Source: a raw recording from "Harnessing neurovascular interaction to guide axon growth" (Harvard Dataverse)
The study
The authors grow microvessels from human brain endothelial cells (hCMEC/D3, unlabelled) and GFP-labelled human brain pericytes in a collagen/hyaluronan gel inside a microfluidic device, and study vessel alignment, barrier function and the relation of vessels to axons. No neurons or axons are described in this assay.

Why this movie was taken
It is one of many fields recorded for the barrier assay. 4-kDa FITC-dextran is perfused through the gel, outside the vessels; other recordings add thrombin. Here the file name indicates culture without flow, perfusion at 1 µL/min and no thrombin; day 5 is according to the paper. A single confocal plane is shown in grey (488 nm): pericyte GFP (bright cells) and dextran (diffuse) share this channel, and cells or lumens that exclude dye look dark. 61 frames, 60 s apart, 0 to 60 min; 0.82 µm/pixel. Time 0 is the first frame; when perfusion began is unrecorded. Contrast is fixed (gamma 0.7), images are smoothed and shrunk, and drift is uncorrected. An abrupt view change at frame 57 is an inferred sample or focus shift. The field need not contain a lumen.

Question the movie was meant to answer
How does dextran fluorescence outside and inside any vessel lumens change over time during perfusion without thrombin?

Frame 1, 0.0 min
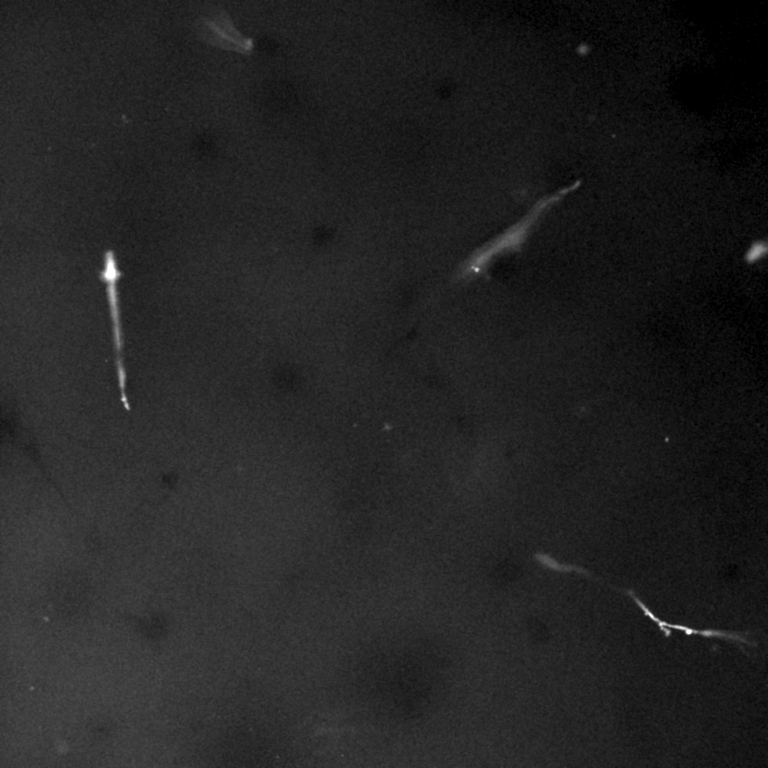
Human brain pericytes and unlabelled brain endothelial cells share a collagen/hyaluronan gel here. In vivo, brain endothelial cells join into tubes sealed by tight junctions, and pericytes wrap the outside and help stabilise that barrier. The experiment tests the seal from outside in: 4-kDa dextran, small enough to move readily through the water-filled gel, is supplied around the vessels, so a tight lumen should stay dark while a leaky one fills. Without thrombin, which opens endothelial junctions, this recording gives baseline behaviour.

At time 0, dextran is probably already in the gel, since a diffuse signal fills much of the field. It falls off toward the upper right, which fits dye still spreading, though uneven illumination could contribute. The GFP pericytes are sparse and spread: one is a straight spindle with a bright, probably thicker body, another is broader, and a third signal is a thin, kinked, beaded process that may belong to more than one cell. Small dark spots between them exclude dye and are probably unlabelled endothelial cells or rounded cell bodies. A faint dark streak at the left edge could be a cell process or narrow vessel, but no walled lumen is clear, so this field may mainly report dextran in the gel.

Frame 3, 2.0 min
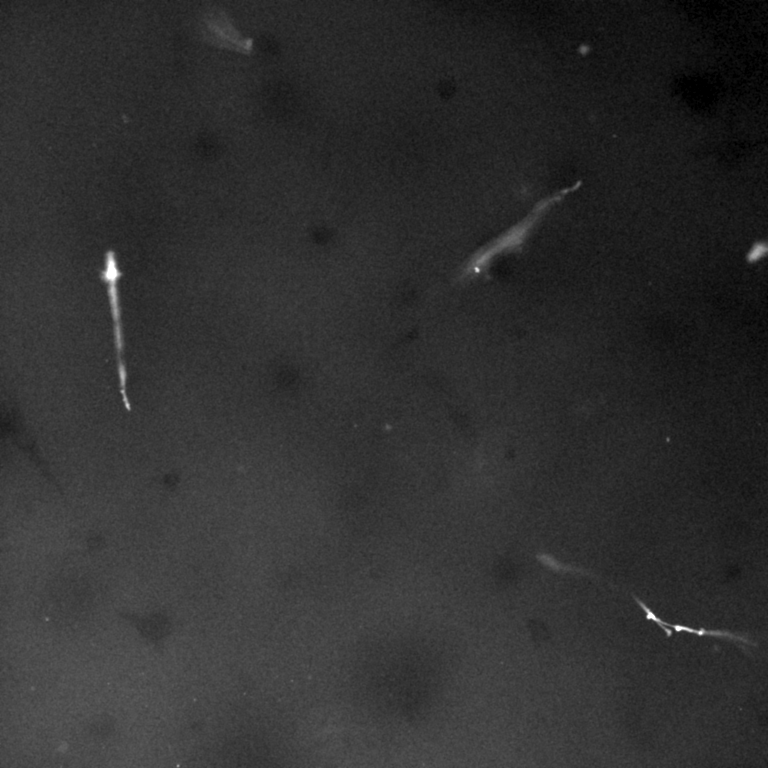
Dextran is still accumulating in the gel: the background rises by about half over these two minutes, including toward the upper right, where it was weakest. As dye fills the water around them, cells that exclude it stand out better, most clearly a rounded dark body near that corner that was almost lost at time 0. Uneven illumination alone would not produce this rise, so dye spreading by diffusion, perhaps helped by slow flow through the gel, is the likelier cause. None of the dark bodies visibly fills, but without a clear lumen this shows exclusion by cells rather than a vessel barrier.

The kinked pericyte process is remodelling quickly. Its bright swellings shift and regroup from minute to minute, and a short side branch lengthens and separates from the main strand. Cytoplasm or membrane is probably being redistributed along it by actomyosin. The faint link to the neighbouring GFP-positive body becomes harder to see, but its brightness above the gel is nearly unchanged, so rising dextran is hiding it rather than the link thinning. The other pericytes hold their shape, which argues against a field-wide focus change.

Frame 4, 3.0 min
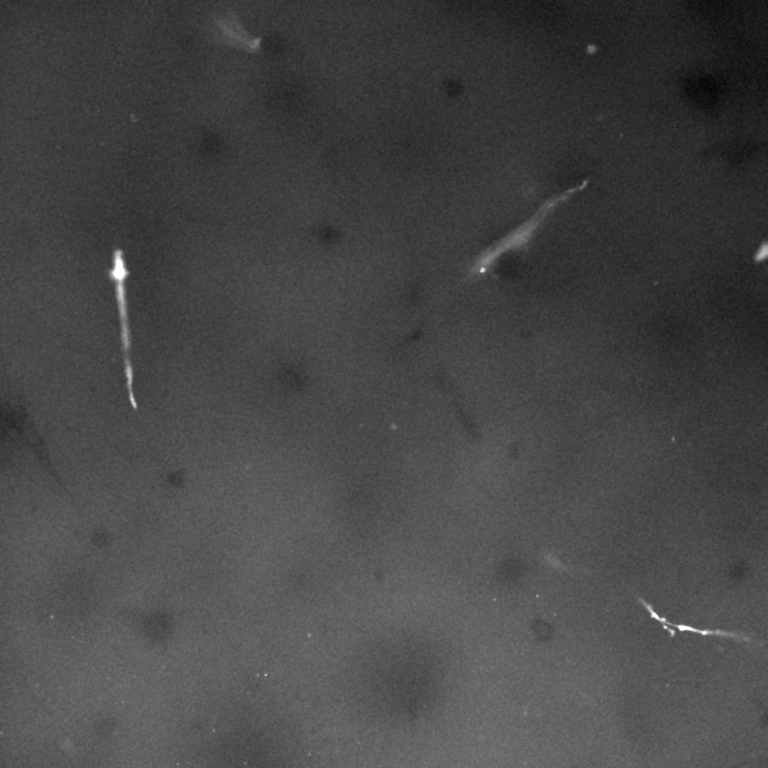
Dextran loading suddenly quickens: the gel brightens more in this one minute than in the two before it, most strongly in the lower region, as expected if dye is arriving mainly from below. In the same minute the gel itself is pushed sideways, by about 3 µm low in the field and about 6 µm near the top, carrying its cells along. Such an uneven displacement is gel shear rather than a simple stage shift or migration, and its timing suggests that a change in perfusion pressure or flow is driving dye in faster than diffusion alone. That cause is inferred, since flow is not measured here.

Rising contrast exposes dye-excluding structures that were faint before, including a slender dark strand near the centre and a streak by the upper-right dark body. These are probably elongated endothelial cells or thin sprouts, revealed rather than newly formed. Neither shows walls around a lumen, so barrier tightness still cannot be judged.

The kinked pericyte keeps remodelling: a large swelling breaks into smaller beads, and its side branch becomes a string of beads with only a faint link to the main strand. The neighbouring GFP-positive body fades mainly because the gel around it is brightening.

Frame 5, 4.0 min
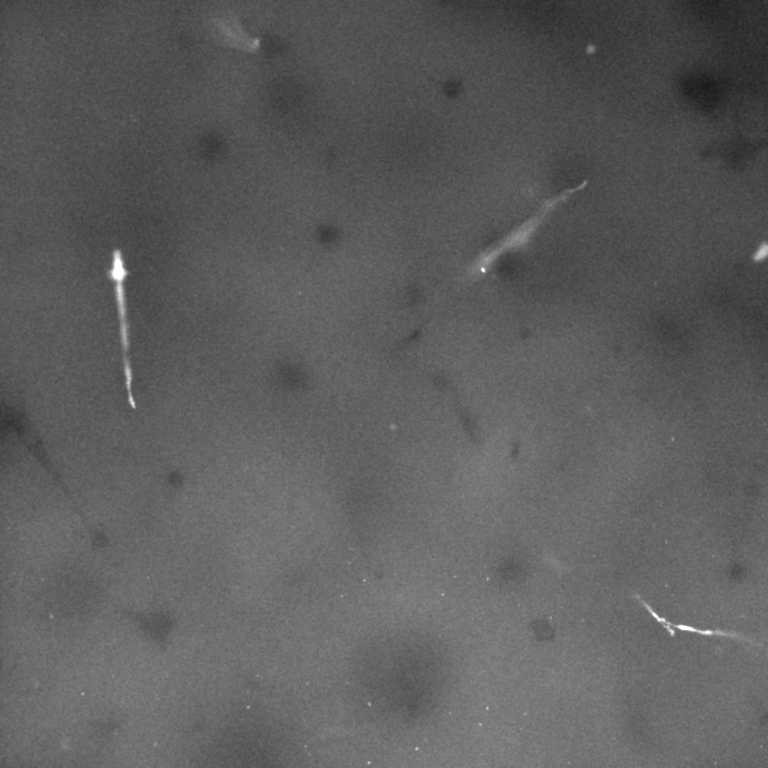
Dextran pours into the gel faster this minute than in the last, with a strong rise around the broad pericyte and towards the upper right, so the late-loading side is gaining dye too. The gel stays in its displaced position, so the altered perfusion has probably not ended. A 4-kDa dextran typically takes minutes to diffuse a few hundred micrometres in an open gel, so a surge this abrupt across the whole field probably includes convection through the gel or supply from another depth. Bright specks scattered through the lower gel differ from those a minute ago, so they are probably mobile dye aggregates or debris.

The brighter gel outlines more cell shape. The dark body at the left edge now shows a long, tapering process reaching toward a small dark body, and the one near the upper right has several arms. These are probably spread endothelial cells or sprouts, already present but newly visible; no walled lumen is evident.

The kinked pericyte's side branch again looks joined to the main strand, and its beads are less distinct. The earlier separation was therefore probably brief thinning or a focus effect, not lasting retraction.

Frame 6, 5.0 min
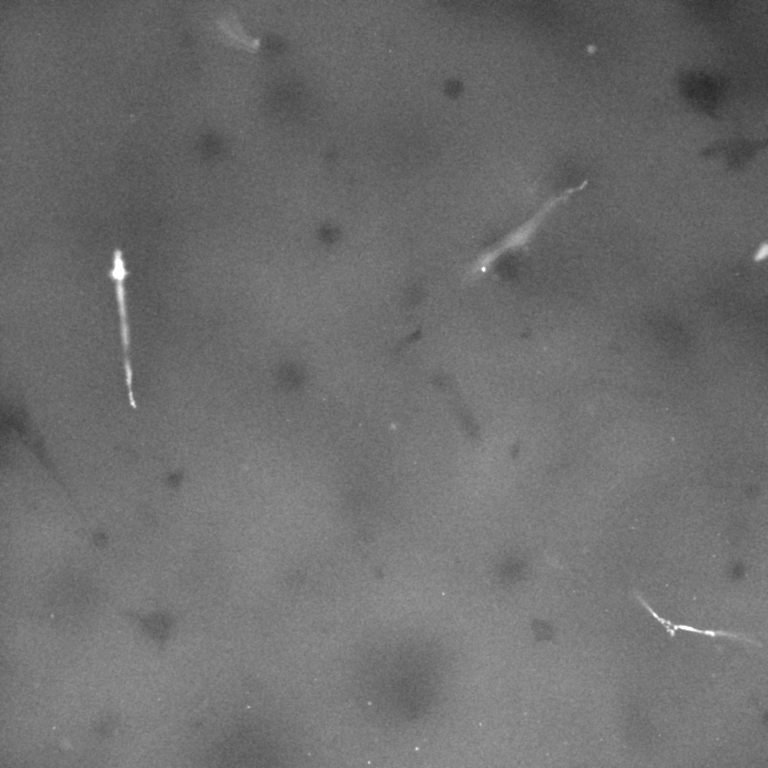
Dextran is evening out across the gel: the background rises again, with a clear gain around the broad pericyte and toward the upper right, so the late-loading side is catching up, though its far corner still lags. This fits diffusion down a shrinking gradient, possibly helped by slow flow. The armed dark cell there and the rounded body above it stand out more sharply because dye fills the gel around them but not the cells. A dark body beside the broad pericyte also stays unfilled; it could be an endothelial neighbour, but contact cannot be judged in one plane, and there is still no clear lumen.

The broad pericyte keeps its length and position, and only its thin tip looks slightly more kinked and beaded. Its body looks paler mainly because the surrounding dye is brighter, not because it has lost GFP. The kinked pericyte's side branch is beaded again near the junction, so its beading comes and goes within minutes, through local reshaping or small focus changes, without net retraction.

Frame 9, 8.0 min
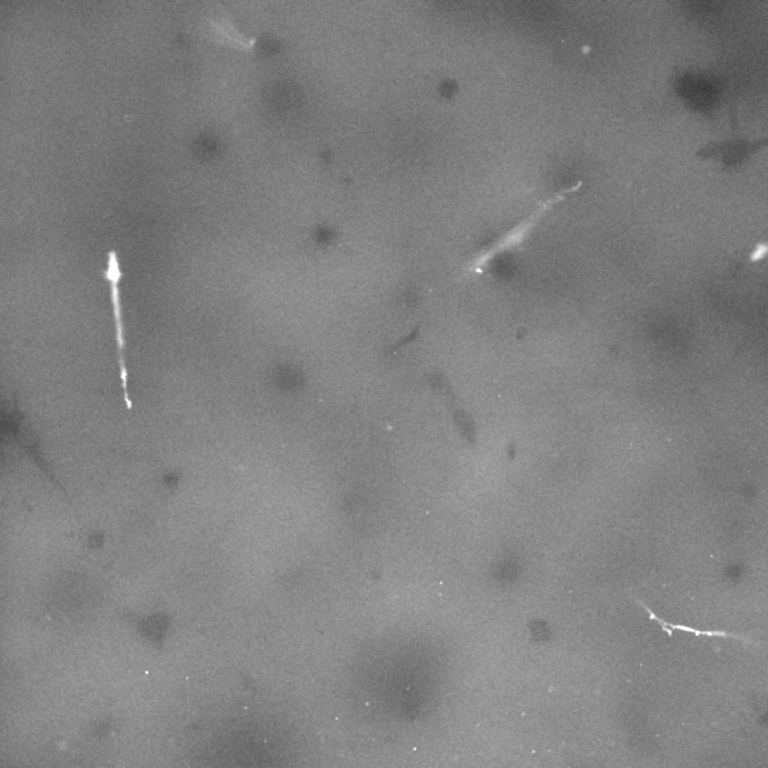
Dextran continues to load the gel, but the surge is over: the gain per minute falls to about a third of its peak by 6 minutes. In that same minute the gel springs back by roughly 2-4 µm toward its earlier position. This fits a pressure or flow change relaxing, after which a slower supply takes over. The far upper-right corner still lags, the dark bodies stay unfilled, and no lumen has appeared.

The kinked pericyte's upper arm loses brightness: over three minutes its signal above the gel falls by about 40%, although most of its reach remains and a swelling now sits on it. The main strand keeps most of its signal. Brighter dye around the arm can explain only part of this, so the arm is also thinning, losing GFP or tilting out of focus.

The spindle pericyte, steady until now, has a thickening short of its tail tip that was already present but becomes brighter and more compact at 7 and 8 minutes. The tail keeps its length, so cytoplasm or membrane is probably gathering locally, or the thickening is coming into sharper focus.

The armed dark cell near the upper right shows a thin upward process. Since the surrounding dye is still brightening, this is probably revealed rather than newly extended.

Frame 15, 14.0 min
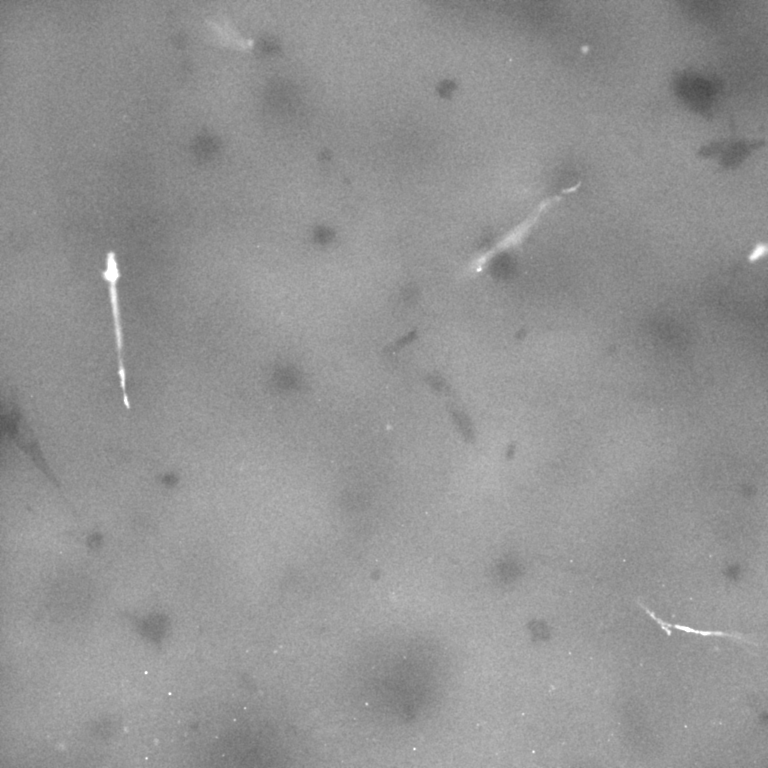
Dextran is still entering the gel, but more gradually: the background rises by about a fifth over these six minutes, where earlier a single minute did more. This slowing fits diffusion down a shrinking gradient, although the far upper-right corner still lags. The dark bodies remain unfilled, so their membranes still exclude the dye. A second dark body is now clearer on the other side of the broad pericyte, which may lie between two endothelial neighbours, but one plane cannot show contact or a lumen.

The dim GFP-positive process beyond the kinked pericyte's arm has crossed from brighter to darker than the gel: it matches the dye at about 9 minutes and shows as a faint dark line by 11, along the same path. A weakly labelled cell that excludes dextran would do this as the dye rises, so the process has probably stayed where it was. The kinked pericyte again shows a faint gap beside its branch point.

The broad pericyte keeps its length while the strand behind its tip thins to a faint link, most clearly by 11 minutes and again at 14. Cytoplasm is probably shifting locally, or that stretch may dip out of focus. The spindle's tail thickening stays in place without retraction.

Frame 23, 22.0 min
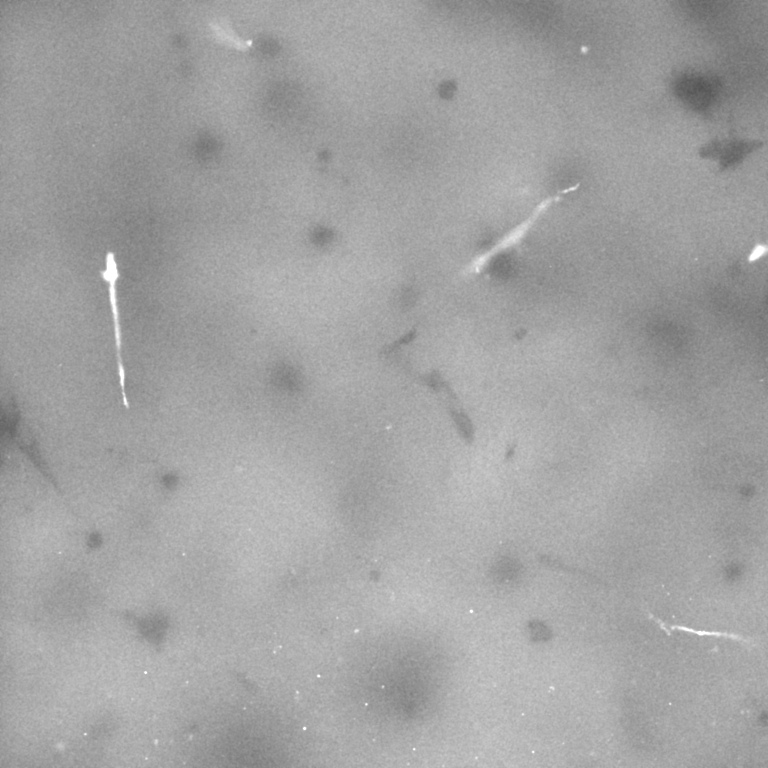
Dextran is still loading steadily: the gel gains about 15% over these eight minutes, nearly evenly from top to bottom. The rate is lower than before but has not stopped, so supply still exceeds loss. The far corner keeps a nearly constant fraction of the central brightness, so its dimness is no longer mainly late arrival. The dark bodies stay unfilled, and no walled lumen has appeared to test the barrier.

The kinked pericyte's upper arm fades gradually rather than snapping back. Its visible reach is similar at 18 and 20 minutes and shorter by 22, while its signal above the gel falls by more than two-thirds. The near part of the main strand also dims while its far end is a little brighter and sharper. That pairing fits a sloping process passing through the focal plane as well as it fits local loss of cytoplasm, so retraction is not established.

The dark line beyond the arm becomes distinct and leads into it, along the course of the dim GFP-positive process seen at the start. It is probably that process, outlined by dye, although an endothelial process with the pericyte lying along it would look similar. In the centre, the dark slivers look more nearly linked, while the broad pericyte's body sharpens, which also suggests slow movement through focus.

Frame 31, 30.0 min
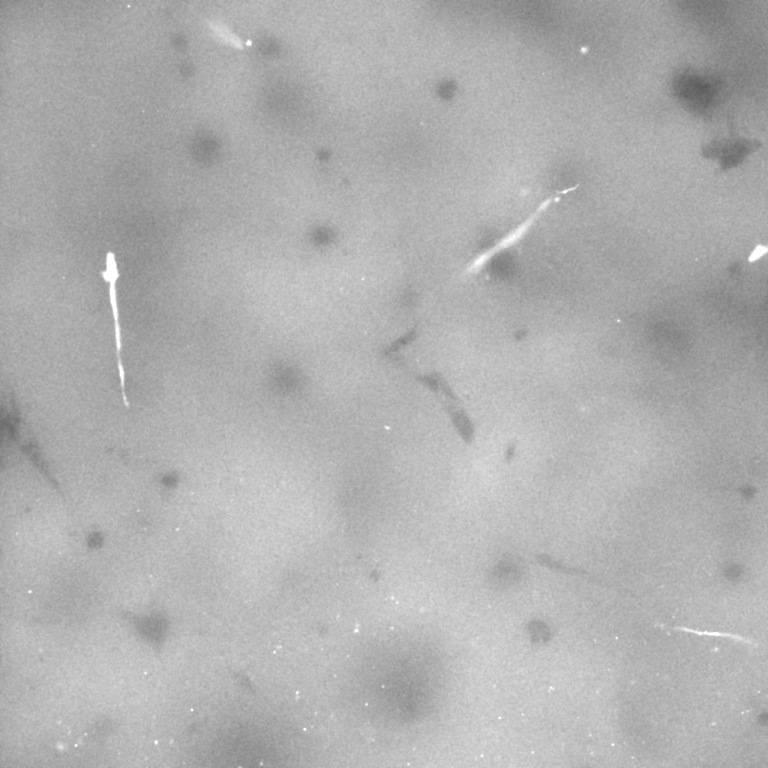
Dextran keeps entering the gel at almost the same slow rate: the background gains about 12% over eight minutes, so this plane is not yet at balance. The dark bodies stay unfilled, and there is still no clear lumen to test.

The kinked pericyte's signal shifts along its length. The upper arm separates from the main strand by a faint gap around 26 minutes and is reduced to a few dim beads by 30. The near part of the main strand loses about half its signal over the same interval, while the far end grows slightly brighter and narrower. The loss is therefore not confined to the arm. Because one end fades as the other sharpens, with no end pulled along the strand, a tilted process drifting through the focal plane explains much of it, though cytoplasm may also be draining from the arm.

Other cells show the same pattern. The spindle pericyte's tail tip dims while its shaft becomes narrower and brighter, and the broad pericyte's body sharpens. The slender dark strand by the kinked pericyte deepens along its existing path, and the central chain's link deepens without lengthening. These changes together point to slow axial drift of the gel rather than sprouting.

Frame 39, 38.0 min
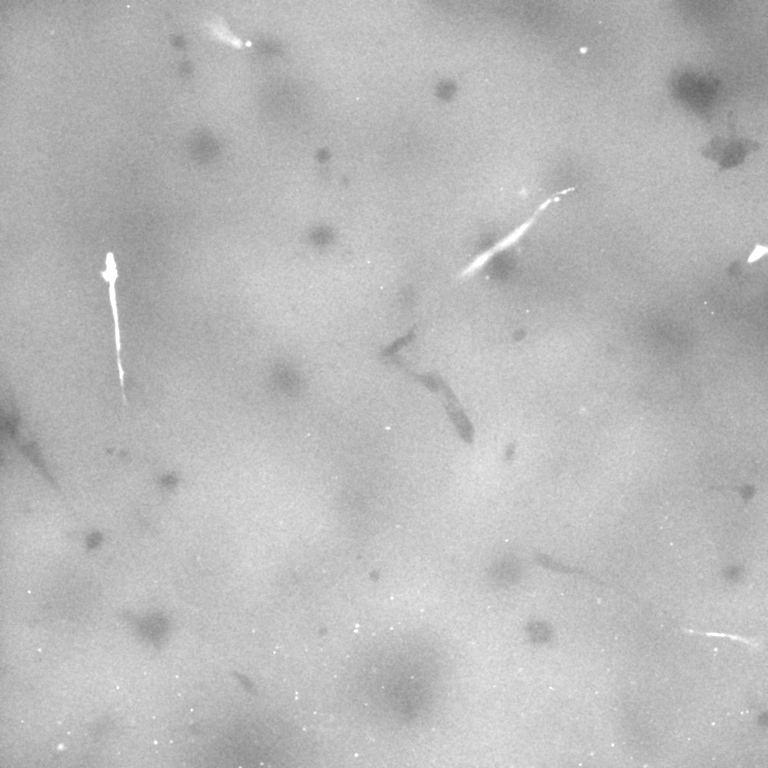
Dextran loading is slowing but not finished: the gel gains about 8% over eight minutes. The dark bodies remain unfilled, and there is still no clear lumen to test.

The kinked pericyte's last dim arm beads disappear and the near end of its main strand fades to less than half its signal, while the far end keeps its reach and becomes narrower. Where the bright upper arm lay, a thin line slightly darker than the gel now shows. Something that excludes dye therefore still occupies that path, so the arm cannot simply have been pulled back. It may be a thinned, GFP-poor process, or an endothelial process that the pericyte lay along, with focus drift removing the brighter part from view.

The spindle pericyte repeats this arrangement: its tail tip fades in place without shortening, while its shaft sharpens. The broad pericyte also becomes narrower and brighter. Simultaneous fading of some ends and sharpening of other parts in three separate pericytes is better explained by slow axial drift than by three coordinated contractions. The central chain's link is also clearer, probably for the same reason, so endothelial extension is not shown.

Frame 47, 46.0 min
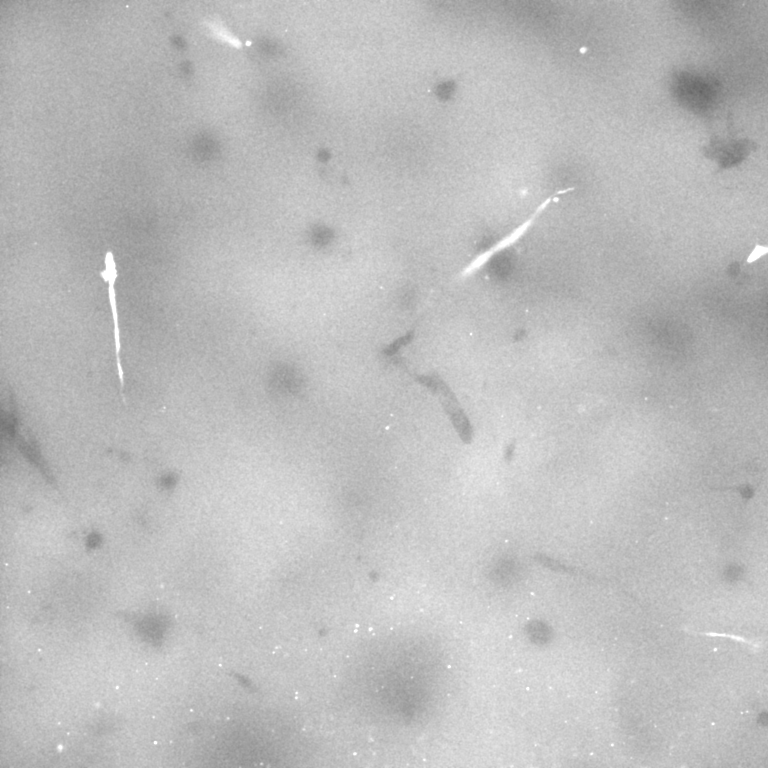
Dextran in the gel now reaches a plateau: the background gains only about 3%, nearly all of it before 44 minutes, and the far upper-right corner remains dimmer. A difference this lasting is probably not late dye arrival, so uneven illumination or out-of-focus cells may contribute. The dark bodies stay unfilled, but with no clear lumen, they report exclusion by cells rather than vessel tightness.

The pericytes change little more. The kinked pericyte's near end dims slightly further, to a faint thread, while its far end holds. The spindle's tail tip remains a faint remnant, and the broad pericyte keeps its width and brightness. The drift through focus has therefore probably almost ended. Because it ends at about the same time as the slow rise in dextran signal, part of that late rise could come from a changing depth rather than from new dye.

The central dark chain keeps its link, with no loss of contrast. The elongated dark cells still look continuous in this plane, but one section cannot distinguish touching cells from processes overlapping in depth.

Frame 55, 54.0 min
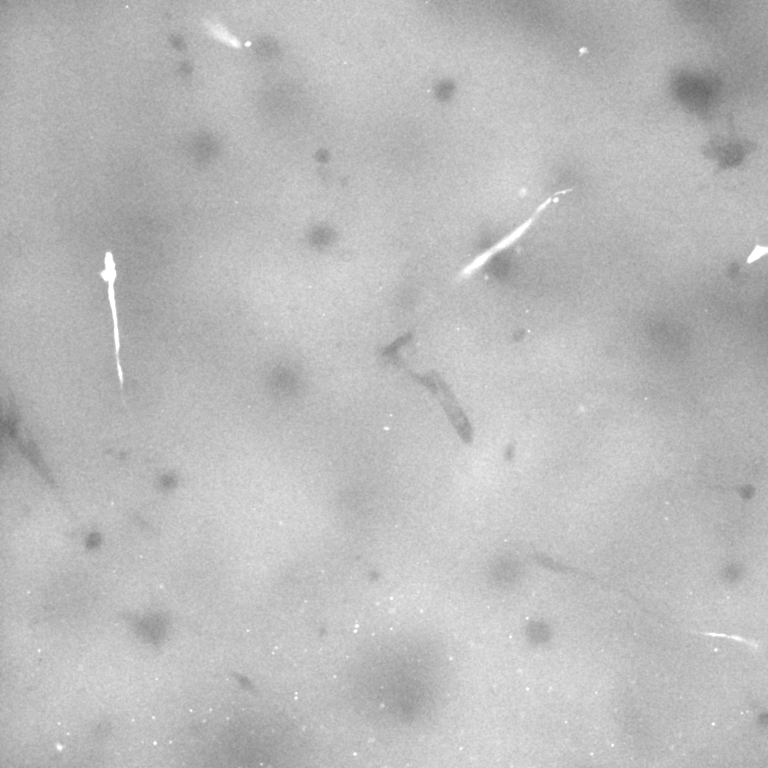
Dextran in the gel stays at its plateau, with no gain and if anything a fall of about 2% over these eight minutes, so supply and spread are roughly balanced here. The rounded dark cells remain unfilled. The longer central dark segment has a paler core between darker edges, but this is not new: a similar pattern has been detectable since about 30 minutes and has changed little since 38. The core is only slightly brighter than its edges and stays darker than the gel. It could be a narrow lumen, vacuoles or out-of-focus dye seen through a thin cell, so it is not evidence of progressive filling or leakage.

The kinked pericyte changes little, with its far end steady and the last faint thread at its near end nearly gone. The slender dark strand can be followed as a fine line almost to that end, along the path once taken by the GFP-positive arm. Its contrast is steady over these eight minutes, so it is not newly grown. It is most simply a GFP-poor part of the same process that excludes dye, or an endothelial process on which the pericyte lies; this channel cannot tell them apart.

